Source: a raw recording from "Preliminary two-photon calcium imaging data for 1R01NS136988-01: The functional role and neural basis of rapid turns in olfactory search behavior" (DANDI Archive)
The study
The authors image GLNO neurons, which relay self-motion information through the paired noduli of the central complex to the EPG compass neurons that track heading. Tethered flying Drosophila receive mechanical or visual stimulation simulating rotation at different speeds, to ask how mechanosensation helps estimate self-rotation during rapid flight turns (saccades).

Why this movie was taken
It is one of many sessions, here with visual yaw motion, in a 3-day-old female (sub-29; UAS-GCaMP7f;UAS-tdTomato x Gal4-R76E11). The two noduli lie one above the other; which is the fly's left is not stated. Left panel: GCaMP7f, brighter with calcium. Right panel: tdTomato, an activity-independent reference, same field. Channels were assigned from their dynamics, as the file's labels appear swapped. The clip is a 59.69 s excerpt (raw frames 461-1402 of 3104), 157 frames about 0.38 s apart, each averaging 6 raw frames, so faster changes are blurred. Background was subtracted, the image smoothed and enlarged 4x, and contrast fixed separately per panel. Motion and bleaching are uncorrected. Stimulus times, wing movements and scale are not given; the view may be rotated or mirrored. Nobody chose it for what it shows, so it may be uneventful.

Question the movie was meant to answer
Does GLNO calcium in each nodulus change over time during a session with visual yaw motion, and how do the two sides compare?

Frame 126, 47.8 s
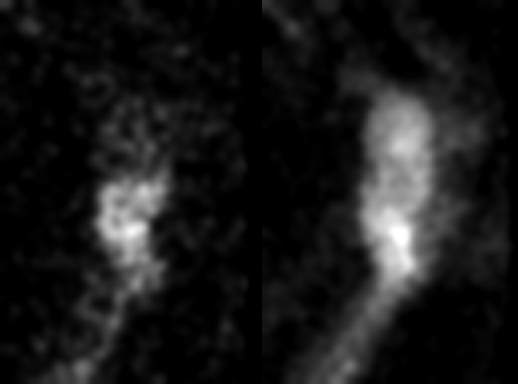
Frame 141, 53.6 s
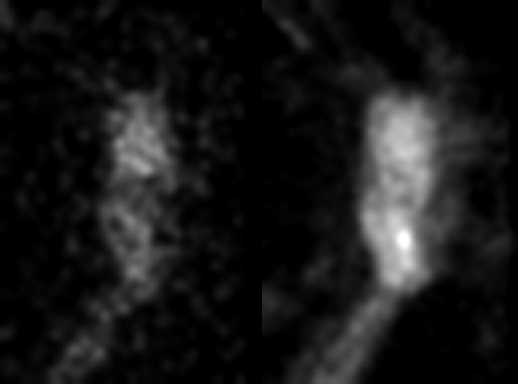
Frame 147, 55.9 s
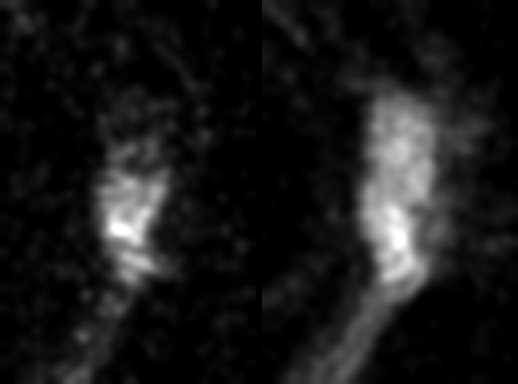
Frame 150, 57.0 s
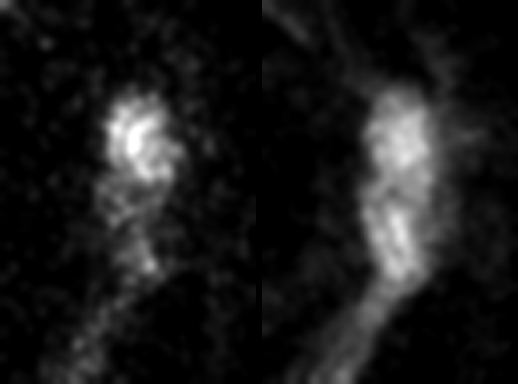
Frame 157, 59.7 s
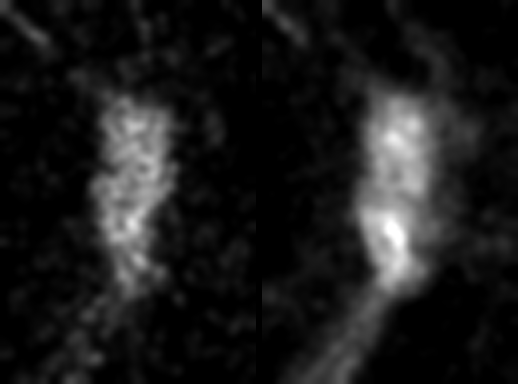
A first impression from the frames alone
A lone lower burst intrudes into an upper pair without resetting the rhythm. Seen: lower terminals surge within one frame at 55.9 s, hold to 56.2 s and weaken by 56.6 s. The upper side then fires at 57.0 s, about the usual interval after its 53.6 s onset. In earlier upper pauses the lower side stayed low. The burst frame also shows streaked GCaMP7f and a rippled tdTomato edge, suggesting tissue movement. Inference: a self-generated turn, perhaps a saccade, may have been superimposed on the stimulus-locked rhythm, so GLNO cells could combine two sources of turn signal.

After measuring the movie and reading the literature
Off-cue turn signal between timed fly responses
In one tethered flying fly, the turn-reporting neurons on one side fired a real one-second burst in 1 of 5 cycles, at a point where the cycle is usually variable; similar bursts occur in two of three other comparable recordings, but whether the fly was turning, or the display moving, could not be tested.

What cannot be tested comes first: no stimulus times or wing record are available, so nothing here shows that the fly turned or that the display was still.

GLNO cells are thought to bring turn information to the noduli, where they contact the P-EN cells that move the fly's compass. The first reader picked out one lower burst at 55.9 s. It is real: lower GCaMP7f rose from 48 to 162 grey levels in one frame, peaked at 178, then fell to 69 as the upper side came on. It is 12-18 SD above earlier lower-side values in upper bouts, and its tract brightened. It occurs in 1 of 5 upper pauses. Tissue movement is not supported by shift, ripple, streak or registration measures. Averaging six raw frames blurs onset and duration, and the excerpt holds only about five cycles, but neither could create a three-frame, one-sided rise. Excerpting could make it look rarer or more special than it is.

Put on a session clock, three sessions from two flies share a cycle near 12.6 s (p=0.01; p=0.005 with a third fly). Single pairs are weaker (p=0.045-0.20), and the period was partly chosen on the tested movies. The upper side leads its window in 80 of 81 frames over four sessions; the lower side leads its own in 62 of 63 frames over three, but in 1 of 20 in rec_16171158. Elsewhere in the cycle activity varies. I infer that the windows are alternating yaw stimuli and that the burst, at 5.5-6.6 s, lies between them. The next upper onset came at 6.41 s, as in 2 of 3 other cycles with an onset; with all cycles, however, that onset is no tighter than the first (SD 0.51 against 0.43 s), so the clock rather than the first bout is not proven to set it.

Lower bursts before the upper window also occur in 2 of 5 cycles of rec_16171165 (frames 90-92 match closely) and 4 of 5 of rec_16171158, but in 0 of 5 of the same fly's other session. Two movies show no clock and cannot be tested.

Variable, perhaps steering-related activity between stimuli is my preferred reading, at about 45%. Unlogged display motion and rebound remain open; only one earlier pause was as deep, and it lacked a burst. A saccade in particular is unproven.

The nearest opened paper is PMC5440168, where P-EN calcium flips between noduli as walking flies turn in darkness. What is left as new is off-window GLNO bursts in flight, cause unknown. The record has no paper, and ten searches found no published GLNO flight calcium.

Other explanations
1. Display motion in the gap (opposite direction, other speeds, closed loop). Not excluded; stimulus log absent. For: rec_16171158 has lower bursts here in 4 of 5 cycles, which could be a stimulus. Against: 0-2 of 5 cycles in the others. About 25%.
2. Rebound after the upper bout. For: the upper side had just decayed to 39. Against: one earlier pause was similarly deep (45) without a burst; the other three were shallower (68-120), so this is a 1-case argument. About 20%.
3. Phase-locked component before the upper window. For: similar phase (5.5-5.7 s) in two flies. Against: 1 of 5 cycles here, 0 of 5 in the same fly's other session. About 5%.
4. Schedule jitter. Against: next upper onset at 6.41 s. About 3%.
5. Motion, focus, display or averaging artefact. Measures ordinary; one nodulus and its tract only. Below 2%.

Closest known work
Nearest: PMC5440168 (opened): P-EN calcium 'flip-flops' between the noduli with self-generated turns of flies walking in darkness (R 0.65, 10 flies). Same: alternating noduli. Differs: P-EN not GLNO, walking not flying, behaviour measured. What is left as new is only that GLNO calcium in tethered flight also alternates with cycle-to-cycle variable, off-window bursts; its link to turning is untested here.
PMC9477501 (passages opened): GLNO provide input to PEN neurons; connectome only.
PMC6283239 (passages opened): R76E11 image of the gall-LAL-NO1 cell; anatomy only.
PMC10175609 (passages opened): locust columnar nodulus neurons tuned to simulated yaw; proposes the GLNO-like TN cells as a possible turn input.
PMC9523382 (passages opened): spontaneous saccades affect HS visual neurons in some cells; different cell type.
No open-access report of GLNO calcium in flight was found; the search covers PMC titles and abstracts only.

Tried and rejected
Motion, streaks and rippled edge: ordinary at frames 147-148. My earlier claim that the second upper onset is tighter than the first: withdrawn, SD 0.51 against 0.43 s with all cycles. My earlier rebound argument from four pauses: narrowed to the one equally deep pause. Clock from two-movie fits: not significant for main plus 165 (p=0.12) or plus 158 (p=0.20). Shift tests: contrast 0.04 main, 0.063 in 169, 0.095 in 158, 0.016 in 165; window steadiness 0.048, 0.159, 0.04, 0.008. rec_16171147 and rec_16171142 show no lock. The period and windows were chosen partly on the movies tested, so these p values are optimistic. Blind burst search: no sandwiched burst in rec_16171169; in rec_16171158, 147 and 142 brief bursts occur at many phases, so in general they are not specific to this phase.

